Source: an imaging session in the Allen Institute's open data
# Inhibitory neurons of visual cortex that are busy on a blank screen and quietened by gratings

Inhibition in cortex is usually expected to rise with sensory drive. In this patch of mouse primary visual cortex, most inhibitory neurons did the opposite. They were steadily active while the mouse sat before a plain grey screen, and they quietened when a pattern drifted across it. Strong gratings suppressed 86% of them and excited 6%. The suppression was deepest for fast patterns, to which most of the few excited cells responded poorly, and it took seconds to wear off. Small body movements pushed the cells back up, abruptly in layer 1 and in the deepest planes, and more slowly in between.

## The cells and the experiment

The upper layers of cortex hold several families of inhibitory neuron. Parvalbumin cells inhibit the cell bodies of excitatory neurons, and somatostatin cells inhibit their dendrites. VIP cells mainly inhibit somatostatin cells, which inhibit them in return. Lamp5 cells dominate layer 1, and Sncg cells form a further small family. In earlier work, responsive parvalbumin and somatostatin cells were almost always excited by gratings, VIP and Lamp5 cells were mixed, and Sncg cells were suppressed (Bugeon et al., 2022, Nature).

Here one five-month-old male mouse expressed the calcium indicator jGCaMP8s in inhibitory neurons regardless of family, so every family name given to a recorded cell below is a guess. A two-photon microscope followed 487 cells for about an hour, in eight planes from 36 to 298 µm deep, each 400 µm wide and sampled about 11 times a second. Activity is given as ΔF/F, the percentage by which a cell's fluorescence exceeds its baseline.

The mouse watched passively, with no task. It saw 1,091 drifting gratings in eight directions, each lasting 2 s and followed by 1 s of grey. Two blocks varied contrast from 5 to 80% at a drift rate of 1 Hz. Two others varied drift rate from 1 to 15 Hz at 80% contrast. On 29 trials the grating was omitted, and six minutes of grey divided the session. The logged stimulus times ran 20 s early and were corrected from the cells' responses. The contrast, rate and direction of each trial were inferred from the numbering of the conditions, so the absolute directions are not independently confirmed. The mouse stood on a wheel but never really ran: it twitched and shuffled, averaging at most 6 cm/s over any second.

## Gratings turn most of the population down

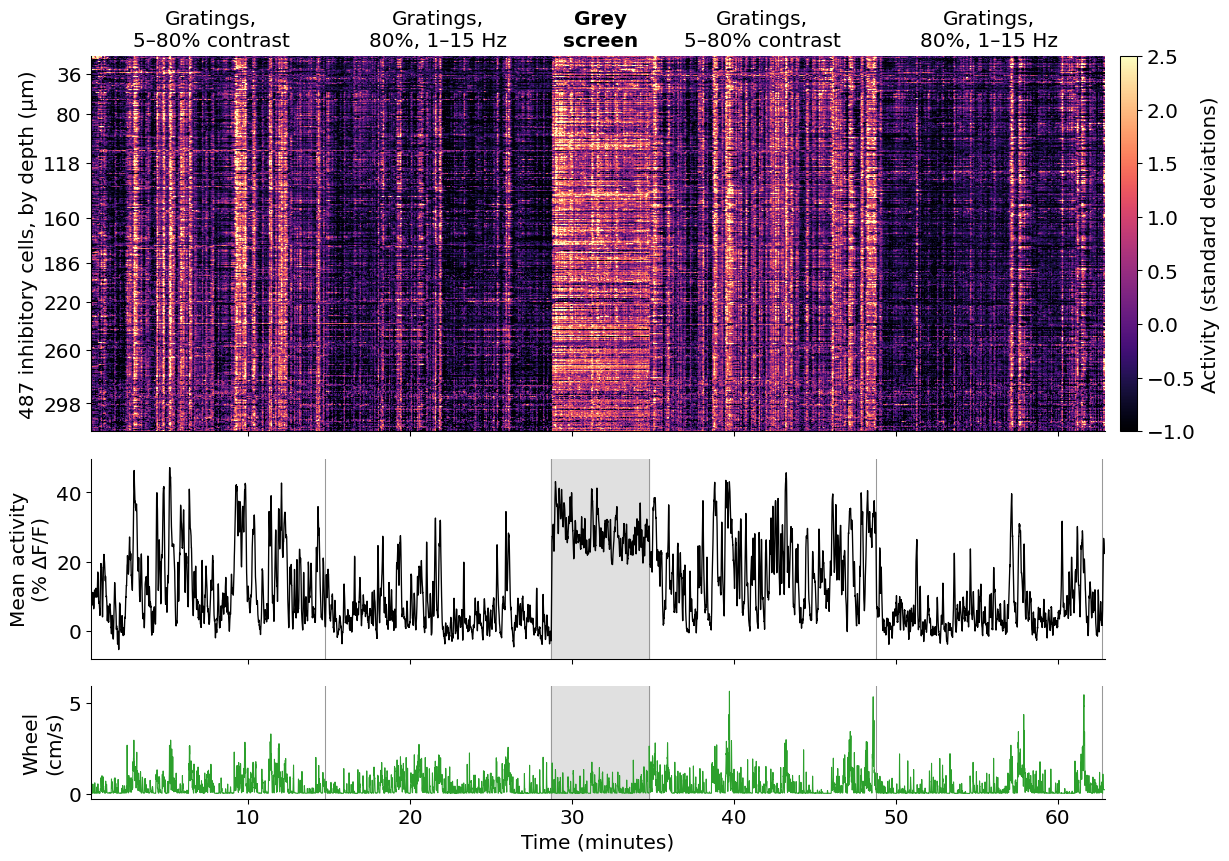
**In a still mouse, grey is the active condition.** The six grey minutes stand out as a bright band at every depth. With the mouse still, mean activity was 28% on grey, 9–14% in the blocks of mixed contrast and 3–5% in the blocks of constant high contrast. Bouts of movement during the gratings could briefly match or exceed the grey level. That level was more than a passing rebound, since it declined only from 33% in the first minute to 27% in the last.

Compared with omitted trials, which happened to start higher, and allowing for movement and starting level, slow gratings of 40–80% contrast suppressed 417 cells and excited 28. Suppressed cells made up at least three quarters of every plane. In the still mouse their activity fell with each doubling of contrast, from 24% with no grating to 19, 13, 10, 6 and finally 4%. Gratings at 8 Hz suppressed 448 cells, or 92%. Under fast gratings the calcium signal began to fall within 0.2 s and was halfway down by about 0.5 s.

The fall belongs largely to the cells themselves. It occurred in a still mouse, in both halves of the session and in the uncorrected fluorescence. The surrounding mesh of labelled fibres also dimmed, but subtracting all of its light still left 68% of cells suppressed by the slow gratings and 10% excited. Blood flow can alter fluorescence too: in one study a label insensitive to activity brightened by about 1% at the onset of running and dimmed during gratings (Yogesh et al., 2025, eLife). Here the change was far larger, as the 296 brightest cells lost a median 47% of their own light between grey and an 8 Hz grating.

**Resting activity is dense and continuous.** Among the 255 cells with the cleanest signals, 83% stood above their own floor at any moment on grey, against 14% late in a 4–8 Hz grating (57% and 6% by a stricter threshold). Only 10 had the strongly skewed traces that mark rare, isolated bursts. The typical cell held a plateau, topped about eight times a minute by a swell 1–2 s wide and roughly 50% ΔF/F high. Continuous firing with a wandering rate is the probable cause, although single spikes cannot be resolved.

On grey these cells wandered fairly independently, with a median correlation of 0.15 between pairs. Over the whole session, with gratings and movement pushing them together, it was 0.47. A high resting rate gives these neurons room to signal by falling silent.

## The excited minority is a poor candidate for the suppressor

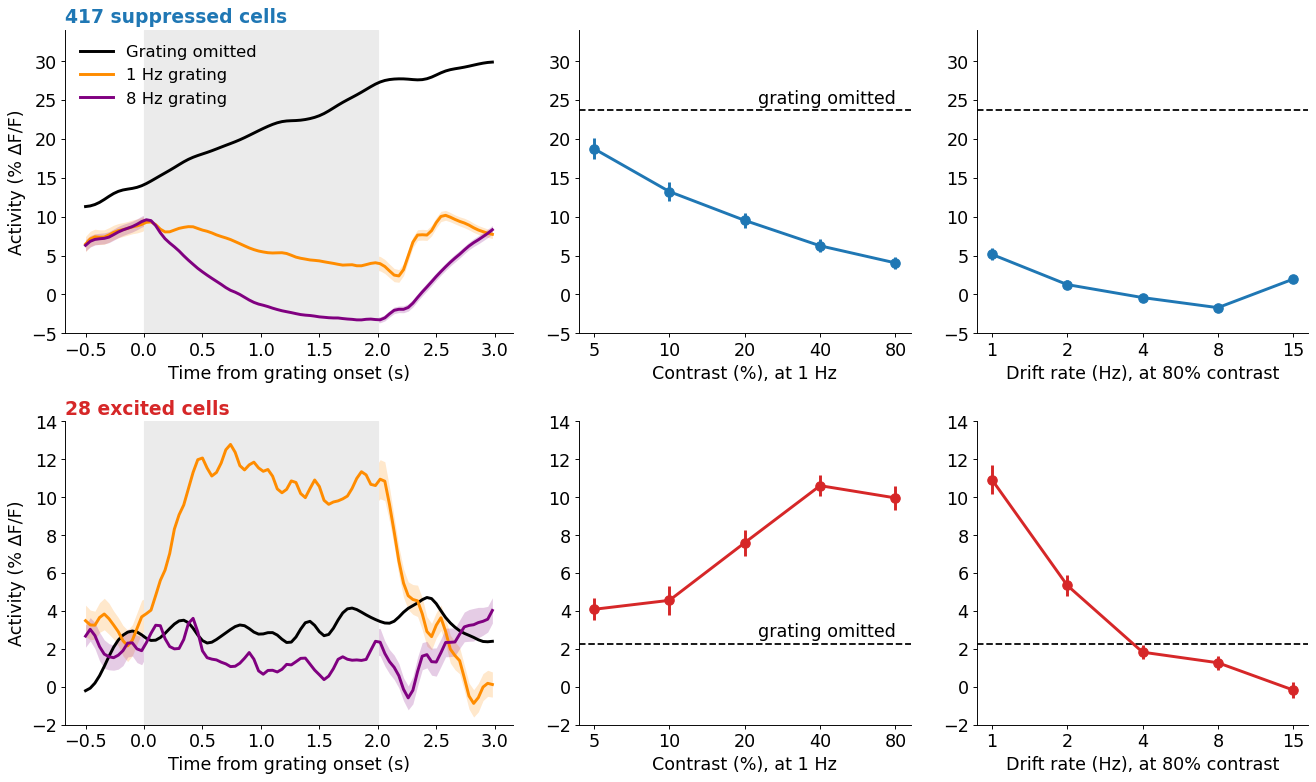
The 28 excited cells mirror the majority. They idled at about 2% on grey and, in the still mouse, climbed with contrast to about 10%. They were commoner below 200 µm, where they made up 10% of cells against 3% above. This resembles somatostatin cells, which favour high contrast while VIP cells favour low contrast (Millman et al., 2020, eLife). The obvious reading is that the minority switches on and inhibits everyone else.

**Drift rate separates the two groups.** The groups were defined in the contrast blocks, so the drift-rate blocks give an independent test. The excited cells averaged 11% at 1 Hz, 5% at 2 Hz and 1% at 8 Hz, and 23 of the 28 preferred the slowest rate. If they alone caused the suppression, it should have eased as they faded. It deepened. Of the suppressed cells, 95% were quieter at 8 Hz than at 1 Hz, and 315 of 417 reached their minimum at 8 Hz, with some relief at 15 Hz.

Variation between trials does not settle the matter. On repeats of a strong, slow grating the two groups rose and fell together, but mostly because movement lifts both. With movement allowed for, their correlation was only 0.15, and it vanished when all background light was also subtracted.

Two observations leave room for an inhibitory source. With the harshest background subtraction, the excited cells kept about half their response at 8 Hz, so they weaken but may not fall silent. And eight cells were excited at 8 Hz, all at 220–260 µm, a number that rose to about 30 with that subtraction. Others like them could lie below the imaged volume.

Another possibility is that fast, large patterns withdraw the excitation that sustains these neurons. In cortex stabilised by feedback inhibition, stimulating the surround of a receptive field lowers excitation and inhibition together (modelled by Obeid and Miller, 2025, eNeuro). That would explain why so many cells fall at once, but no excitatory neurons were recorded to test it.

## Faint gratings reveal a shared bias

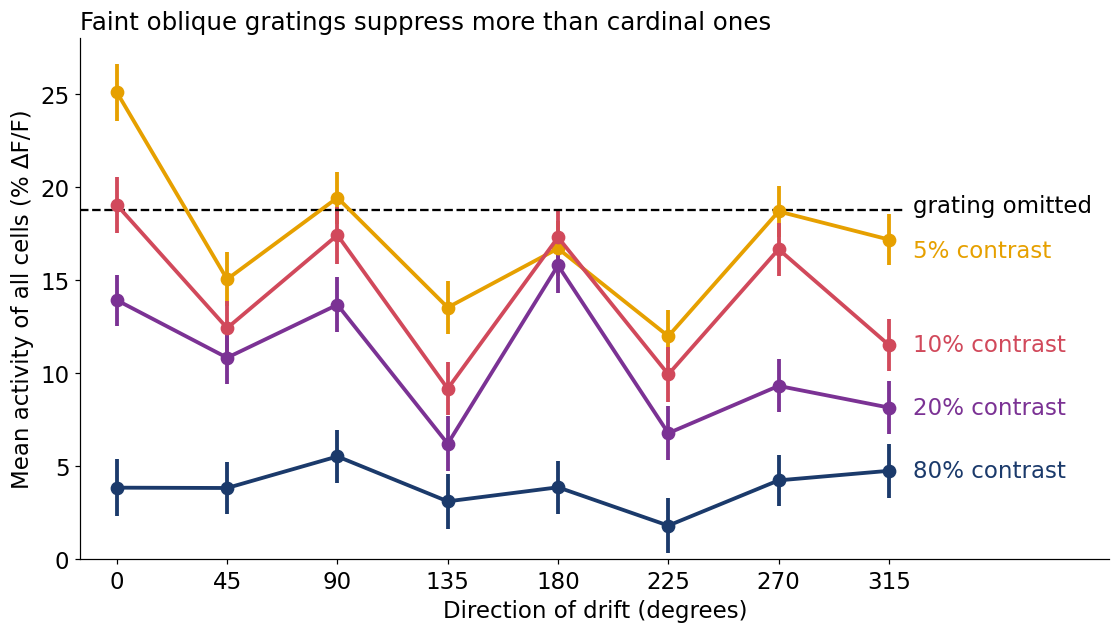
**At low contrast, orientation decides whether suppression happens.** At 5–10% contrast, vertical and horizontal gratings left mean activity at 18.7%, the same as no grating (18.8%). Oblique gratings lowered it to 12.6%. These values cover all cells and allow for starting level and movement, hence the lower level for omitted trials. The difference had the same sign in 92% of cells, appeared in both halves of the session and in the still mouse, and exceeded all of 5,000 shuffles of direction. It was still about five percentage points at 20% contrast, but shrank to about one at 40–80%.

One stimulus lifted the population well above the omitted level. The faintest grating moving at 0°, by convention front to back, brought it to 25%. Millman and colleagues found that VIP cells respond to just this faint front-to-back motion, especially during running. Here the preference showed in a mixed inhibitory population and in a mouse that did not run. A plausible mechanism is that weak excitation, biased towards vertical and horizontal, offsets a less selective suppression until rising contrast overwhelms it. A display that renders faint oblique patterns differently cannot be excluded.

Some 20 to 30 cells outside the excited group responded positively to faint gratings averaged over all directions. About half lay among the 102 cells at 186–220 µm, and almost none among the 198 at 80–160 µm. This grouping is tentative, because its size depends on where the line is drawn.

At high contrast the shared bias faded, but individual cells still distinguished directions. The pattern across the suppressed cells identified which of eight directions was shown on 65% of trials from the other half of the session (50% with all background light subtracted), where chance is 12.5%. The 28 excited cells alone managed 64%, so this small group carries about as much readable direction information as hundreds of the rest.

## Fast and slow cells lie at different depths

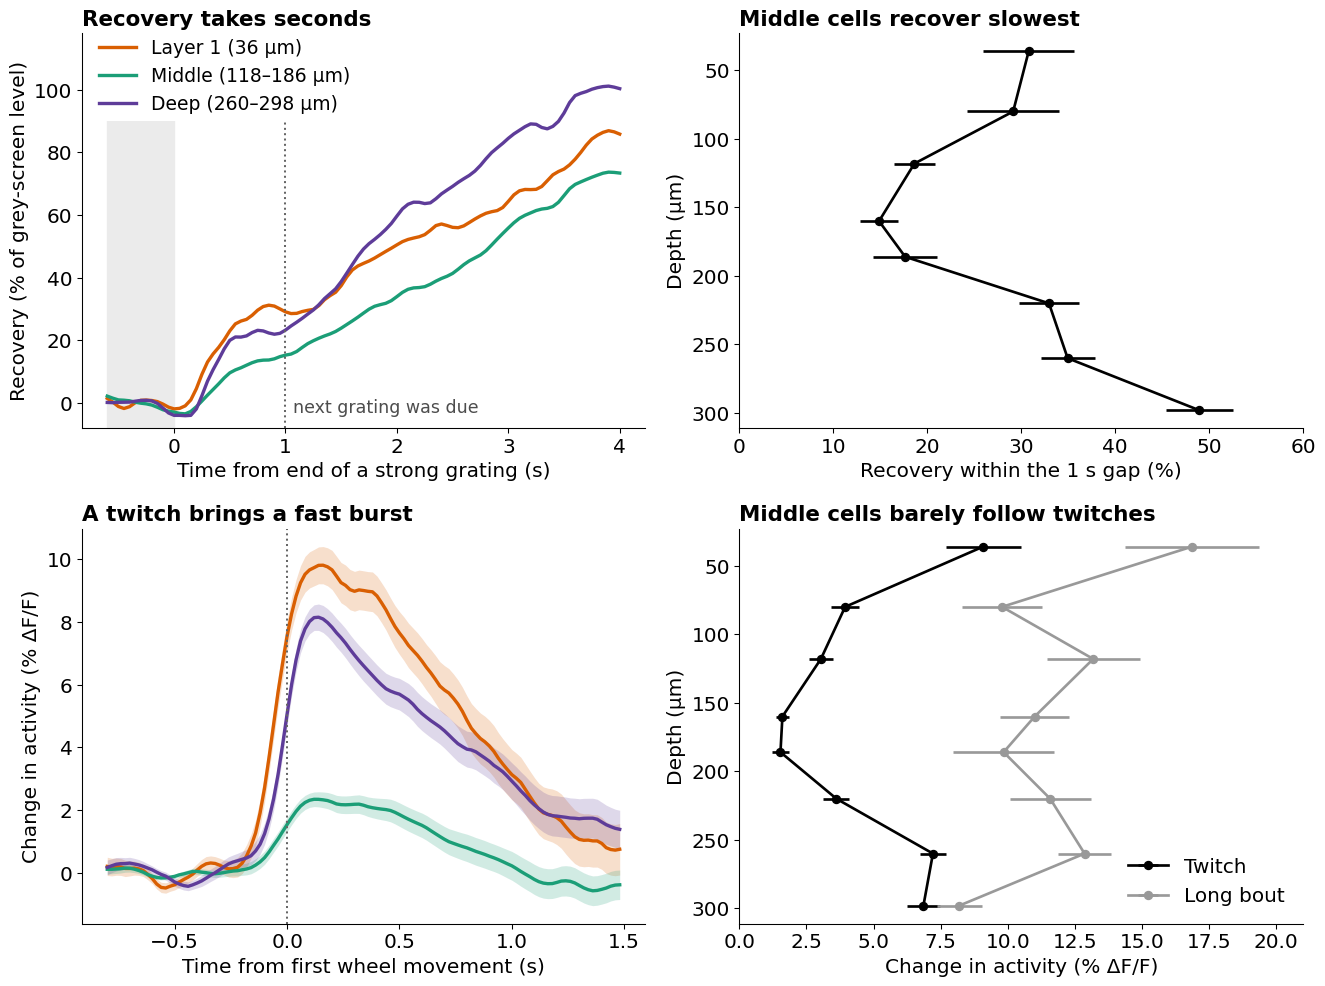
**Suppression outlasts the grating.** On 18 occasions an omitted trial followed a strong grating and exposed the recovery. The suppressed cells regained 23% of the way to their grey level after 1 s, 50% after 2 s and 94% after about 4 s, when those in the middle planes had still made only three quarters of the way. The usual 1 s gap therefore never restored them. The contrast of the previous grating influenced their activity 62% as much as the contrast on the screen, and the one before that about a quarter as much. Their calcium level reports roughly the last six to nine seconds of stimulation.

This slow recovery can pass for a visual response. During 5% gratings, 314 cells rose above their level in the preceding gap, yet only 39 rose more than they did with no grating at all. Most were simply recovering from an earlier stimulus.

Recovery speed was a stable trait of each cell, with a rank correlation of 0.86 between session halves among 307 strongly suppressed cells. Within the gap after a 2–8 Hz grating, the median cell regained 31% in layer 1 (the plane at 36 µm), only 16% at 118–186 µm, and 42% at 260–298 µm. The fall at grating onset was equally quick at all depths, which argues against a sluggish indicator in the middle planes. Slowly decaying inhibition or slowly rebuilding excitation could set the pace, though slow calcium accumulation may contribute.

**Layer 1 and deep cells respond as a twitch begins.** The mouse made 135 isolated twitches, typically moving the wheel 4 mm and nearly always starting backwards. In the first half second of a twitch, 330 cells (68%) became more active and nine less. The rise was 9 percentage points in layer 1, 2 in the middle planes and 7 in the deep planes. At 80 µm, near the bottom of layer 1, it was already down to 4. Twitches were somewhat commoner late in a grating and in the gap, but the rise remained when the average effect of the gratings was removed.

The burst began about 0.1 s before the wheel moved, and layer 1 cells were halfway to their peak some 60 ms beforehand. The population showed no earlier build-up. That lead is about one imaging frame, and muscles tense before a wheel turns, so the cells mark the start of the act without evidence of planning it.

Displacement of the brain would tend to brighten some cells and dim others, whereas this response was almost wholly positive. The microscope images the shallowest and deepest planes as pairs, so signal could leak between them, but the depth profile survived full background subtraction, which left 219 cells activated. The two depths also parted company on grey. The layer 1 burst was undiminished during the 20 twitches there (11 points), so it needs no pattern on the screen, while the deep response was smaller (3 points).

Cells that recovered quickly from gratings also followed twitches best (rank correlation 0.56, or 0.47 within planes). The two measures thus seem to describe one axis, from brisk cells to slow ones. Acetylcholine from the basal forebrain is known to excite layer 1 and VIP cells through nicotinic receptors (Alitto and Dan, 2013, Frontiers in Systems Neuroscience), and it could drive the superficial burst, as could input from motor areas. My guess is that the slow middle band is rich in VIP cells and the brisk deep band in parvalbumin and somatostatin cells, although a burst driven by acetylcholine should then have reached the middle band too.

**Longer movements recruit nearly every cell.** During 67 bouts of shuffling, typically 10 s long, 425 cells (87%) became more active and 16 less, by an average of 12 points across the population. The middle cells, which barely registered a twitch, now rose as much as the deep ones (about 11 points each), and layer 1 rose by 17. Movement also raised 22 of the 28 grating-excited cells. Vision drives the two groups apart, while movement lifts both.

Movement could cancel much of the suppression by slow gratings but only about 30% of that by fast ones. It raised mean activity from 16 to 31% during faint gratings, from 5 to 23% during strong slow gratings, and only from 0 to 8% during gratings of 4–15 Hz. Wheel speed was similar in all three cases, about 1.2 cm/s. The effect therefore needs no real running, and the arousal that accompanies movement is a likely cause, though it was not measured. The weak effect under fast gratings would follow if they hold many cells well below firing threshold. On grey, mild bouts added little, but they supplied only 32 s of data.

## What this says about the circuit

In this mouse, the activity of most superficial inhibitory neurons reflected a balance between two broad influences. Contrast, especially fast-moving contrast, pushed it down for seconds at a time, and movement pushed it up. Depth mattered little for the sign of these effects and much more for their timing.

The extent of the suppression is the surprise. It covers too many cells to be plausibly confined to VIP and Sncg neurons, and it contrasts with the mostly excitatory responses that Bugeon and colleagues found using briefer gratings up to 60° wide and the gaps between them as baseline. The stimulus, the quiet animal and the comparison with omitted trials may all contribute. So may the place: receptive fields were not mapped, and a patch that looks towards the edge of the screen would receive mostly surround stimulation. Calcium imaging may also under-report fast-spiking cells, and pupil and eye position were not available. Whether the falling activity frees excitatory neurons to respond, or means that they have fallen quiet too, is the main question this one session leaves open.

